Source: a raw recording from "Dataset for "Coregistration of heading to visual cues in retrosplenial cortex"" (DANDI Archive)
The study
The authors image calcium in mouse posterior dysgranular retrosplenial cortex, in local excitatory neurons or incoming axons, to ask how the sense of heading is related to visual landmarks. Awake mice are head-fixed under a two-photon microscope in a round chamber with wall cues.

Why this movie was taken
It is one of many recordings in which heading changes in different ways; nobody chose it for what it shows. Here female mouse SKKS091 (TITL-GCaMP6s, Slc17a7-Cre) is slowly turned by its head plate inside a still chamber, in the first, lit rotation block. The single panel shows GCaMP6s in excitatory neurons, brighter when calcium rises. Heading is still at 0° until about 4.5 s, then advances at mostly about 12°/s, slowing near 9-13 s and 43-47 s; one full turn ends at 36.1 s. Cue positions are not recorded. The clip lasts 59.6 s (150 frames, 0.4 s apart, each averaging 4 raw frames; the file's own rate would halve these times). Pixels are 1.63 µm, the field about 780 µm. Frames are digitally turned back and shifted to hold the cells in place, so edges and shading rotate and focus can vary with angle. Contrast is fixed; bleaching is uncorrected.

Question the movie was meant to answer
Does the activity of these neurons vary as the mouse's heading changes, and if so, how?

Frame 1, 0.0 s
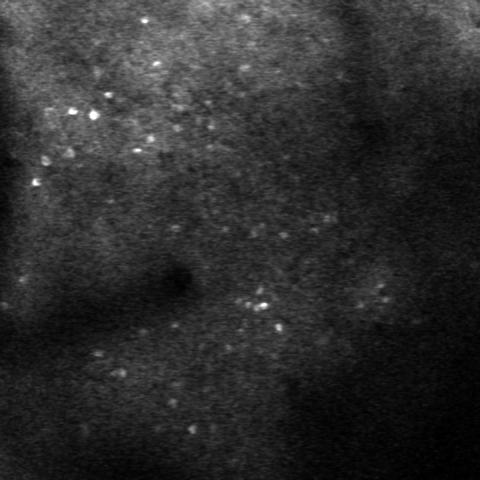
Excitatory neurons of the posterior dysgranular retrosplenial cortex are being filmed while the mouse sits still at heading 0° in the light, giving a baseline before any turning. In other work this area receives visual cortical input and head-direction signals from the anterior thalamus, so its neurons are well placed to tie the sense of heading to landmarks. Some fire over a limited range of headings, others to visual features or to turning itself. When a neuron fires, calcium enters through voltage-gated channels and binds GCaMP6s, whose slow decay stretches a brief burst over a second or more, so responses will trail the heading that drove them. Passive rotation will stimulate the semicircular canals and sweep the wall cues across the retina, while neck movement on the body contributes little.

At this moment a sparse minority of cell bodies, several in one loose group and a small cluster elsewhere, stand out over dim neuropil, while most neurons are too faint to separate. That fits low resting activity, but one frame cannot distinguish recent firing from high indicator expression or a steadily calcium-filled, unhealthy cell. The dark band ending in a round spot is probably the shadow of a surface blood vessel, where weak signal says nothing about activity.

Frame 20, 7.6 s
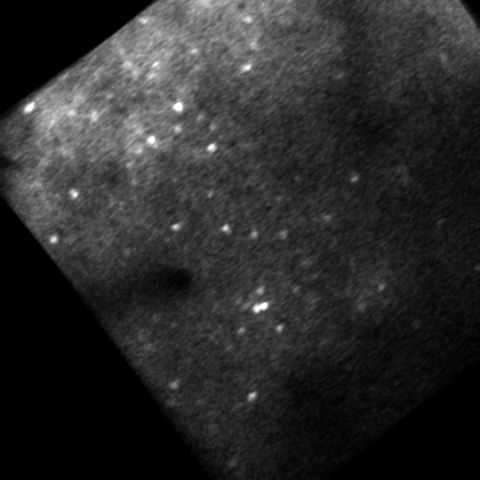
Excitatory neurons changed their activity at different speeds as the mouse turned from 0° to about 37°, some gaining calcium while others lost it. The sharpest change came within the first few degrees: both partners of the close central pair rose by more than half in one 0.4 s step at 5.2 s and stayed high. A neuron nearer the field's edge lost about three quarters of its signal within two seconds of turning, roughly the pace of GCaMP6s decay once firing stops. The brightest pair in the loose group declined more slowly and still kept 40-50% of its signal at 7.6 s, while other neurons in and around that group brightened.

This is what heading-tuned cells would do, but visual motion, turning itself or arousal could also drive it. Calcium also changed at constant heading: one neuron rose about fourfold between 0.4 and 1.2 s and fell by roughly half over the next two seconds, and another more than doubled at 2.0 s. So not every change is driven by turning. Because most of the turnover lies far from the field's centre, a focus shift may contribute, although several central cells stay in view. The fading pair now looks less like permanently calcium-filled cells; a return at 0° would be the test.

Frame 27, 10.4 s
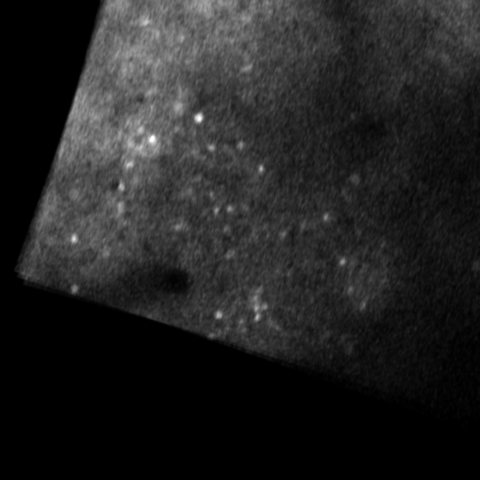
The active set turned over more widely as the recorded heading reached about 61°, but much of this is probably a change of imaged depth rather than of firing. Across the field, many neurons bright at 7.6 s faded together, mainly after 8.8 s, including the close central pair, while fainter bodies appeared beside them. A small dark hole, perhaps a vessel in cross-section, also came into view beside newly visible cells, as a shifted or tilted plane would produce. The earlier note's reassurance from central cells staying in view no longer holds.

The better evidence for firing is one neuron in the loose group that stayed in place: bright since rest, its signal rose further to a peak near 8.8 s, held close to it until 10.0 s and began to fall by 10.4 s. Another nearby brightened sharply between 10.0 and 10.4 s, fast enough for a new burst, though refocusing could add to it. Either could be heading-tuned or driven by a passing cue. Recorded heading slowed from about 9 s while the tissue kept turning at about 12°/s, to about 71°, so even the heading at these moments is uncertain. Neurons rotated out of view cannot be called silent.

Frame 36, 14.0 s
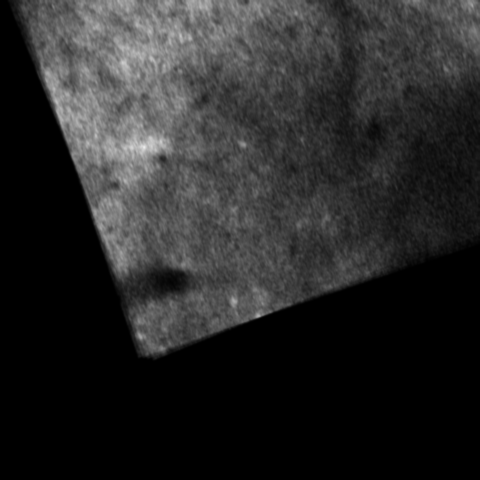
While recorded heading crept from about 61° to 81°, at least one excitatory neuron probably fired before the imaged plane moved away from most cell bodies. A neuron between the loose group and the field's centre, faint at 10.4 s, became one of the brightest by 11.2 s, held its calcium past 12 s, then dimmed sharply between 12.8 and 13.6 s. It rose while most neighbours faded, which favours calcium entry over a general refocus. The brightest cell of 10.4 s lasted until 11.6 s before fading, so these two peaked in an overlapping sequence, as heading tuning or a passing cue might produce. A few cells near the lower tissue edge also brightened, but rotation then carried some out of view. The tissue itself turned steadily from about 71° to 110° over these seconds, so which headings this sequence spans is uncertain by tens of degrees.

By 14.0 s nearly all somata had vanished, while neuropil looked brighter and small dark vessel-like profiles sharpened. The network probably did not fall silent: the plane has likely shifted into neuropil with fewer labelled cell bodies, so neither neuron's decline reliably marks the end of its preferred heading.

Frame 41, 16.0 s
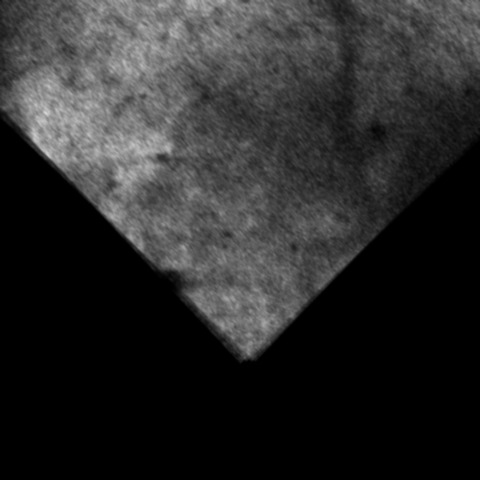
No heading-related firing can be read from these excitatory neurons as the recorded heading moves from about 81° to 105°, because almost no cell bodies lie in the imaged plane. The last few small bright profiles, near the lower tissue edge and in mid-field, fade by about 14.8-15.2 s. No soma then shows a sustained rise, and the neuropil keeps its diffuse, fine-grained glow.

That glow pools calcium signal from many dendrites and axons of labelled neurons, so it could hide tuning differences between cells. Its modest brightening could reflect input to the network, but the uneven shading that turns with the field explains it as easily. The large vessel shadows hold their positions in the tissue until the edge cuts one off, while tiny dark holes, probably capillaries or unlabelled cells, sharpen by 16.0 s. The region is therefore still the same, which supports a depth shift over sideways drift or network silence.

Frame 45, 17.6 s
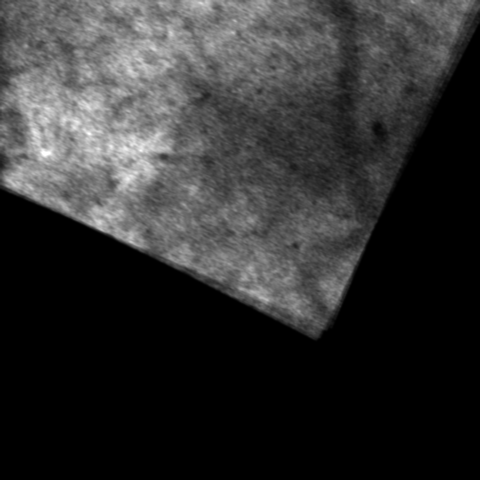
At least one excitatory neuron may have fired as the recorded heading moved from about 105° to 125°, the first soma-sized calcium signal since the cell bodies faded from view. A compact profile roughly 15 µm across, lying in bright neuropil near the tissue edge, is at most faint at 16.4 s, rises by 16.8 s, peaks around 17.2 s and stays bright at 17.6 s. That fast rise and persistence fit a short burst reported by GCaMP6s, perhaps tied to this heading or to a wall cue now in view.

The evidence is weak, however. At 16.0 s this spot lay right at the field's edge, so its baseline is unknown, and the surrounding neuropil brightened too while a round vessel-like hole sharpened, so illumination or focus was still changing. A cell body or a thick dendrite coming into the plane could look the same. No comparable somata appear elsewhere, so the plane probably remains largely in neuropil, and most neurons' activity at these headings is still unseen.

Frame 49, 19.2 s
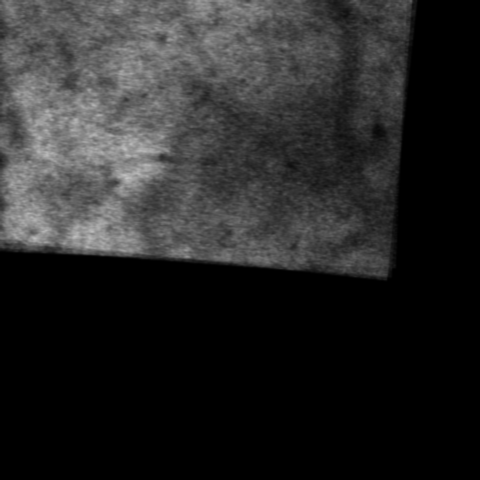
The possible burst near the tissue edge ended as the recorded heading moved from about 125° to 144°: the compact profile was still bright at 18.0 s, faint by 18.4 s and nearly indistinguishable from the surrounding neuropil by 18.8 s. Losing half its contrast within about 0.8 s is at the fast end for GCaMP6s after brief firing, and a signal confined to roughly 115-135° could reflect heading tuning or a passing cue.

The fade does not settle the matter, because the neuropil dimmed and lost its bright grain over the same seconds, and a fainter patch nearby faded too. Since the profile lost contrast even against that dimming neuropil, uniform darkening alone cannot explain it, but a depth shift could. The main vessel shadows stay put while some small dark holes sharpen and then blur, which favours such a shift over sideways drift. No other soma brightens, so the lower neuropil glow is not good evidence that the network quietened.

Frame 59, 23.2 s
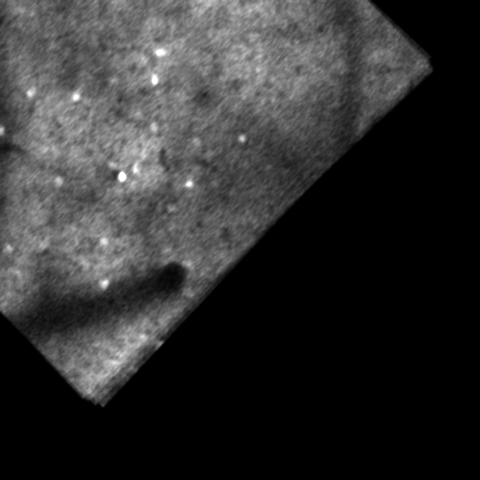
Cell bodies of the excitatory neurons are back in view as the recorded heading moves from about 144° to 195°, and a few of them probably fired in sequence. A few faint profiles appear by 20.0-20.4 s, then a dozen or so somata across the field by 22.0-23.2 s. So widespread a return suggests the plane moving back to soma depth, which supports the earlier reading that the network had not fallen silent.

The best evidence for firing is a pair of somata roughly 20-25 µm apart: one is clearly bright by 21.2 s and the other by 22.0 s. By 23.2 s the first has nearly faded while the second stays bright. A depth shift would less easily split such close neighbours, so calcium probably fell in one alone.

The neuron beside the large vessel shadow, bright at 22.0-22.4 s, also dims as two mid-field neurons brighten. Such turnover could reflect different preferred headings or passing cues, although changing focus still contributes.

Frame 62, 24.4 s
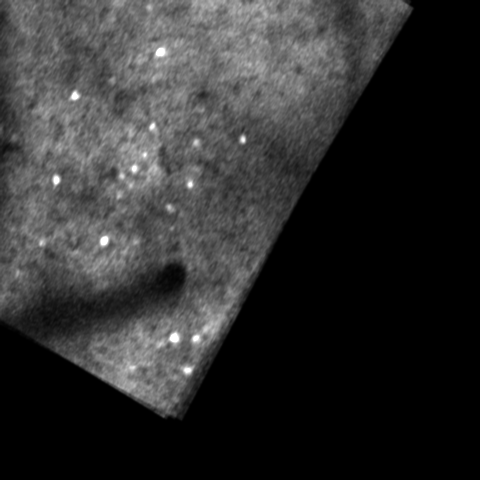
Active excitatory neurons kept turning over as the recorded heading moved from about 195° to 210°, but not all of this is firing. The best candidates are two somata that brightened steadily in place, one lateral to the loose mid-field cluster and one short of the large vessel shadow, while the neuron beside that shadow faded by 24.0 s. These opposite changes within about 70 µm could reflect different preferred headings, passing cues or uneven refocusing.

In the close pair noted earlier, the second soma has now dimmed too, to about half between 24.0 and 24.4 s, while the first stays dark; a separate soma about 20 µm away is the one now more distinct. Successive loss of both partners weakens the earlier reading that calcium simply fell in one alone, because a plane sliding past them would do the same.

Beyond the vessel, neurons brought in by rotation are very bright near the moving field edge, and two then become faint as the edge passes outward. One drops sharply between 24.0 and 24.4 s, faster than GCaMP6s usually decays. That outward progression suggests a focal band travelling with the edge, so it is poor evidence for sequential firing.

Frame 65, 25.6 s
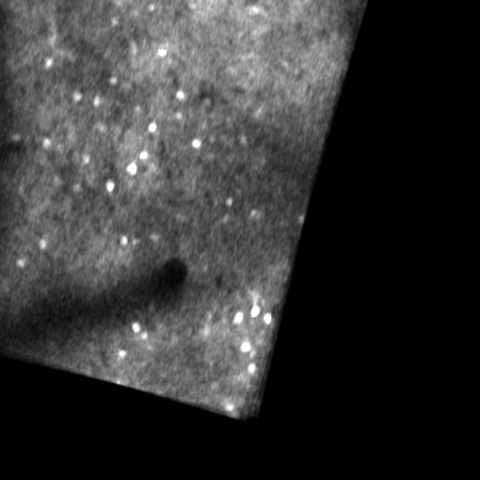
Most of the sudden turnover among these excitatory neurons, as the recorded heading moved from about 210° to 226°, is probably a depth shift rather than synchronized firing. Between 25.2 and 25.6 s, the brightest soma beyond the large vessel shadow and another lateral to the mid-field cluster vanish, while a dozen or more others appear across the field. GCaMP6s rarely loses so strong a signal in 0.4 s, and the vessel shadow stays put, which argues against sideways drift.

The two somata I called the best candidates at 24.4 s are now weaker evidence: the lateral one is among those that vanish, and the one short of the vessel dims by 25.2 s and then disappears as well.

Two or three neurons in the mid-field cluster remain visible throughout and brighten, so they may be firing at these headings, although better focus could do the same. The bright group at the moving edge was mostly outside the field at 24.4 s, so when its calcium rose is unknown.

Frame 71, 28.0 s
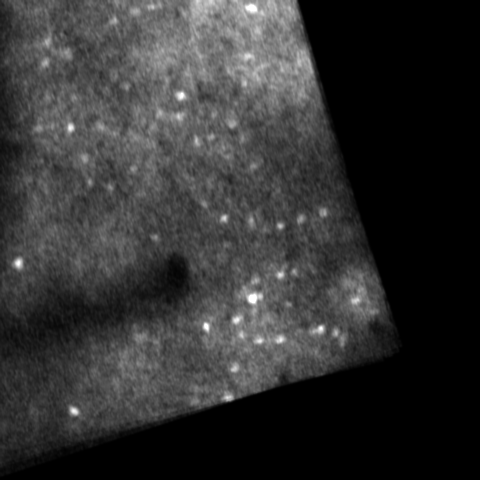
One neuron probably fired, and a second may have, as the recorded heading moved from about 226° to 263° while the plane slipped again around them. The neuron between the vessel's rounded end and the group at the moving edge was faint at 25.6 s, brightened progressively to 26.4 s and held its calcium through 27.6 s before weakening. It rose while several of that group faded, so it could prefer these headings or be following a passing cue, though local refocusing remains possible. Across the field, the neuron above the vessel shadow is weaker evidence: it first appeared at 25.6 s, in the same step as the wider exchange of somata, and reached its peak by 26.4 s. It did stay bright even when most mid-field somata vanished.

Between 27.6 and 28.0 s, most of the mid-field cluster and the pair beyond the vessel nearly disappeared as new somata appeared near the moving edge. That is too abrupt and widespread for GCaMP6s decay, so a depth shift is likelier. The cluster neurons I thought might be firing at 25.6 s are mostly among those lost, so the end of their activity cannot be read.

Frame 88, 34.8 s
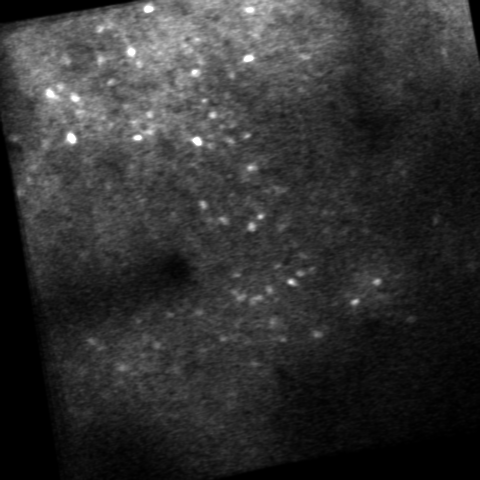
Excitatory neurons kept changing in staggered fashion over about 80° more of the turn, to about 342°, though the imaged plane was still shifting. The clearest candidate lies in the far field beyond the mid-field row: barely detectable at 28.0 s, it rises by 30.4 s and stays bright to 34.8 s while neighbours come and go, suggesting sustained firing rather than one brief focus change.

In the group beyond the vessel's rounded end, the brightest soma fades by 31.2 s as one about 60 µm away peaks, then that one is gone by 32.4 s. Two somata across the vessel shadow peak around 32.4 s and fade. These could be different preferred headings or passing cues. The far-field somata that brighten together by 34.8 s sit in brighter neuropil, so illumination or depth probably contributes.

The neuron above the vessel stays visible to 33.6 s with a dip, arguing against narrow tuning, then rotates out of view.

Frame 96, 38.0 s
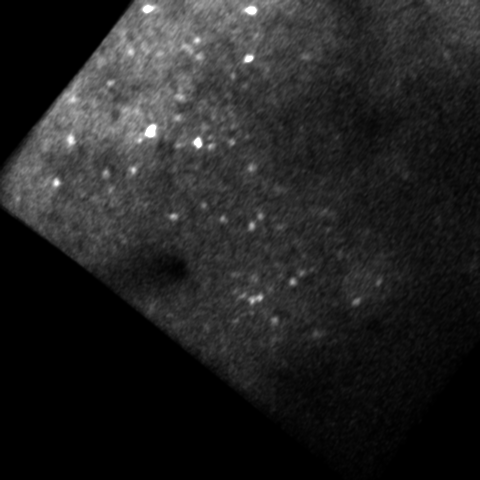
At least one excitatory neuron probably fired strongly as the mouse completed the recorded turn and began a second, from about 342° to 24°. A far-field soma, faint until 35.6 s, strengthens by 36.0 s, becomes the brightest there by 36.4 s (a few degrees past 0°) and holds its calcium to 38.0 s. A neighbour about 25 µm away fades, while another soma about 80 µm off stays steadily bright, so a general refocus is unlikely, though local tilt could contribute. Its position matches the loose-group neuron that peaked around 8.8-10 s, so it is probably the same cell, active again early in the turn.

Several surrounding somata brighten around 36.0-36.4 s and fade together by 37.6 s as the neuropil dims, which fits a depth or illumination change at least as well as firing. Nearer the vessel, a few neurons rise more gradually, one clearly only from 37.6 s.

The return to 0° gives a mixed test. A soma where one partner of the first fading pair lay is bright again until 36.4 s and dims by 37.2-37.6 s, as on the first departure, but the other partner's position stays dim, so any repeat is partial.

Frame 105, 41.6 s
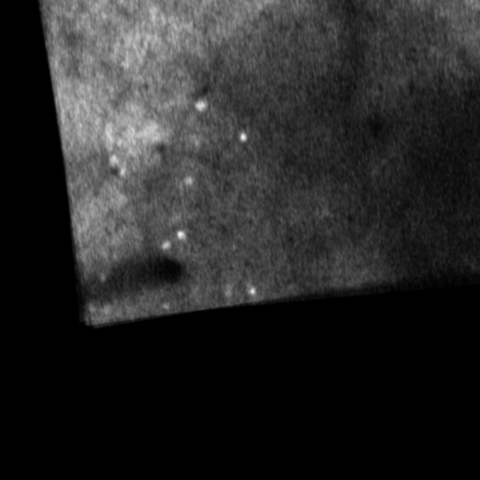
The imaged plane probably moved off one layer of excitatory neurons and on to another as the mouse turned from about 24° to 70° of its second lap. The strong far-field soma stayed bright to 39.2 s, then lost about half its signal by 40.4 s. That pace would fit GCaMP6s decay, but its steadily bright neighbour faded too, so the end of its firing cannot be read. Other somata appeared by 40.0 s, including a pair flanking a small dark hole, probably a capillary. A similar hole emerged beside new cells at 10.4 s, which suggests that the depth shift recurs with rotation angle and could itself mimic heading tuning.

The clearest signals repeat the first lap. Two somata where the sequential pair of 10.4-12 s lay brighten again in the same order, one bright by 39.6 s and the other by 40.4 s. Tuned or cue-driven neurons would repeat in this way, but so would a plane returning with angle. In the new group, one neuron peaked around 40.0 s and faded while the pair beside the hole stayed bright, and two between that pair and the vessel shadow peaked near 40.8 s. By 41.6 s most had dimmed in brighter neuropil, as before the first lap's loss of somata.

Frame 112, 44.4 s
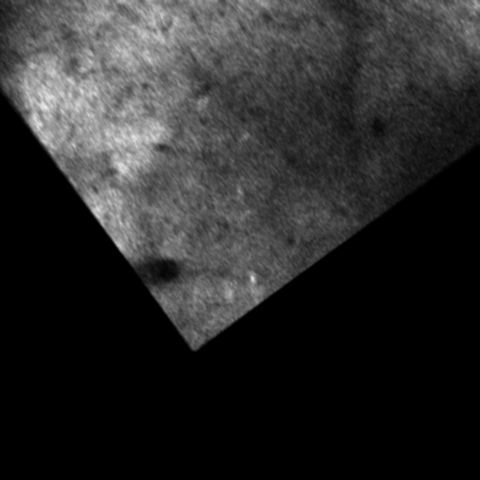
The turn to about 96° carried the imaged plane away from most excitatory cell bodies again, so the disappearance of their signals cannot be read as the end of firing. Somata across the field dim together from 42.0 s and are faint or gone by 43.2 s (roughly 89°), while neuropil stays bright and a small dark hole sharpens with a thin, probably capillary, line leading from it. The first lap lost its somata at broadly similar headings, which strengthens the case that depth varies with rotation angle.

Firing may have differed briefly within the pair beside the vessel's rounded end, about 30 µm apart: one neuron brightened at 42.0 s and overtook its partner, then both faded. A calcium rise in one cell or a local tilt could explain this.

Near the moving edge, one soma brightened by 42.4 s and another profile appeared by 43.2 s; both were still visible at 44.4 s, the first weaker. First-lap cells also brightened near this edge, but I cannot match them securely, and a recurring depth shift would repeat too.

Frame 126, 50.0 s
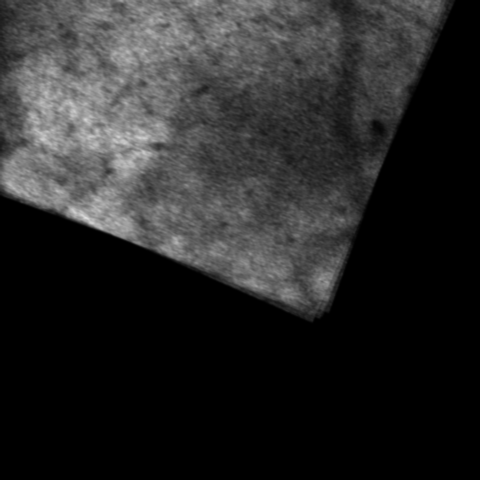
Two excitatory neurons probably changed their firing while the mouse was almost stationary, the clearest such evidence for some time. From 44.4 to 46.4 s heading stayed at 96-99°, so rotation-linked depth shifts should be small. Over those seconds the bright soma near the moving edge lost about two thirds of its signal, a pace that fits GCaMP6s decay. Meanwhile another profile, at the corner of the field, brightened, although its position there makes edge effects possible. As turning resumed, the soma returned within about 0.4 s to over half its former signal by 47.2 s and held it past 48 s. Firing that falls at rest and recovers with motion suggests dependence on turning speed, visual motion or arousal rather than heading alone. However, the neuropil dimmed and recovered in parallel, by 15-20%, so a small depth change could contribute.

As turning continued to about 129°, the corner profile dimmed and was then carried out of view. A compact profile, faint but in the same place as the one of 16.8-18.0 s, appeared around 48.8-49.6 s. The plane otherwise remains mostly in neuropil, as at similar first-lap headings, which further supports an angle-dependent depth shift.

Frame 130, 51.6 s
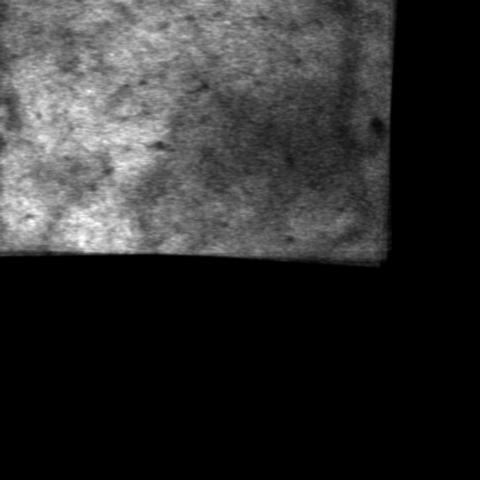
Excitatory cell bodies remain out of view as the mouse turns from about 129° to 150°, so most of these neurons' activity at these headings still cannot be read. No soma-sized signal rises and persists in the visible tissue. The compact profile near the tissue edge, which brightened at roughly these headings on the first lap, shows again only as a faint, flickering spot, last seen clearly at 50.4 s. Its recurrence in the same place slightly strengthens the idea of a heading- or cue-related response, but a structure that comes into focus at this angle would recur too.

The neuropil brightens gradually toward the tissue edge, most in the half away from the large vessel shadow, and becomes more grainy by 51.6 s. Pooled calcium in many dendrites and axons could contribute, perhaps from input driven by turning or vision. Shading that rotates with the field is at least as likely, because the brightening is broad. Small dark profiles, probably capillaries, sharpen in place by 51.6 s, which points to a small focus change rather than sideways drift.

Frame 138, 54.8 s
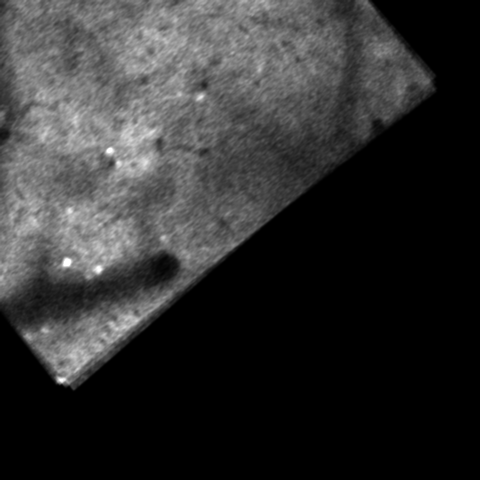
Excitatory cell bodies are coming back into view as the mouse turns from about 150° to 191°, and a few may also be firing. Two somata nearly 60 µm apart beside the large vessel shadow emerge first. One is visible by 53.2 s, while its neighbour is barely detectable, then brightens steadily and overtakes it by 54.4-54.8 s. The neuropil does not brighten to match, so stronger illumination is an unlikely cause. At the same stage of the first lap, a soma in the first one's place was bright while the neighbour's place stayed nearly dark, so the neighbour's rise probably reports firing that differed between laps, although a slight tilt could do the same.

In mid-field, a soma beside a small dark hole appears by 54.4 s, and others, including one across that hole and one next to another hole, are clearer by 54.8 s. Somata returned at broadly similar headings on the first lap. That recurrence fits the proposed angle-dependent depth shift, although heading-tuned or cue-driven firing would also repeat, so neither explanation is excluded.

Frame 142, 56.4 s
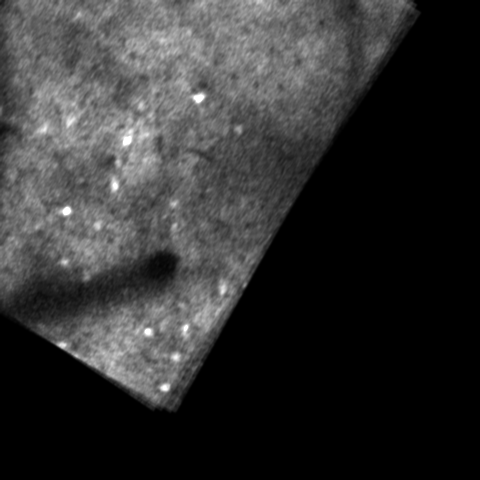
The set of visible excitatory neurons turned over quickly from about 191° to 211°, and a moving focal plane probably accounts for most of it. Within the mid-field pair flanking a dark hole, about 25 µm apart, one soma bright at 55.2 s loses half its signal in 0.4 s and is gone by 56.0 s, too fast for GCaMP6s decay; its partner lasts slightly longer, then fades as somata on either side of them appear. A pair in the same place faded in the same order on the first lap, as a plane sweeping past them with angle would produce. Beside the large vessel shadow, one soma disappears by 56.0-56.4 s and the other dims sharply at 56.4 s. The hole loses sharpness while the large shadow stays put, which favours a depth or tilt change over sideways drift.

Two neurons are better candidates for firing. One, between the vessel and mid-field, brightens sharply by 55.2 s and holds. Another, beside a different hole, reaches its plateau by 55.2 s; at the same stage of the first lap that hole was in view but no bright soma lay beside it, so its calcium probably differed between laps. Cue, arousal or a small difference in focus could explain this. Somata beyond the vessel emerge from 56.0 s, several near the moving edge.

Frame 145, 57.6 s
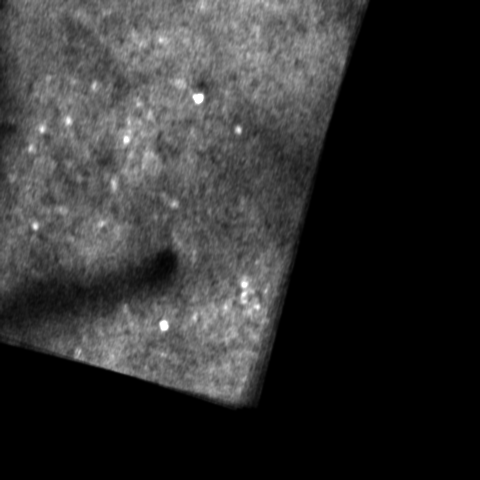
The neuron beside the mid-field dark hole remains the best firing candidate as the mouse turns from about 211° to 227°. It stays near its peak while others come and go, and a soma about 80 µm away, toward the moving edge, brightens steadily in place. Sustained calcium entry could reflect preferred headings or a passing cue, although better focus remains possible.

Beyond the large vessel shadow, depth change probably dominates. One soma loses its signal by 56.8 s and two others by 57.2 s, mostly too fast for GCaMP6s decay. Meanwhile a neighbour about 25 µm from the first is dim at 56.8 s and then becomes the brightest there. It could be firing, but this swap between neighbours looks more like a sliding focal plane.

The neuron between vessel and mid-field fades by 57.6 s, so that candidate from 56.4 s is weaker. The tight cluster emerging at the moving edge has no earlier baseline, so its brightness does not show when those cells fired.

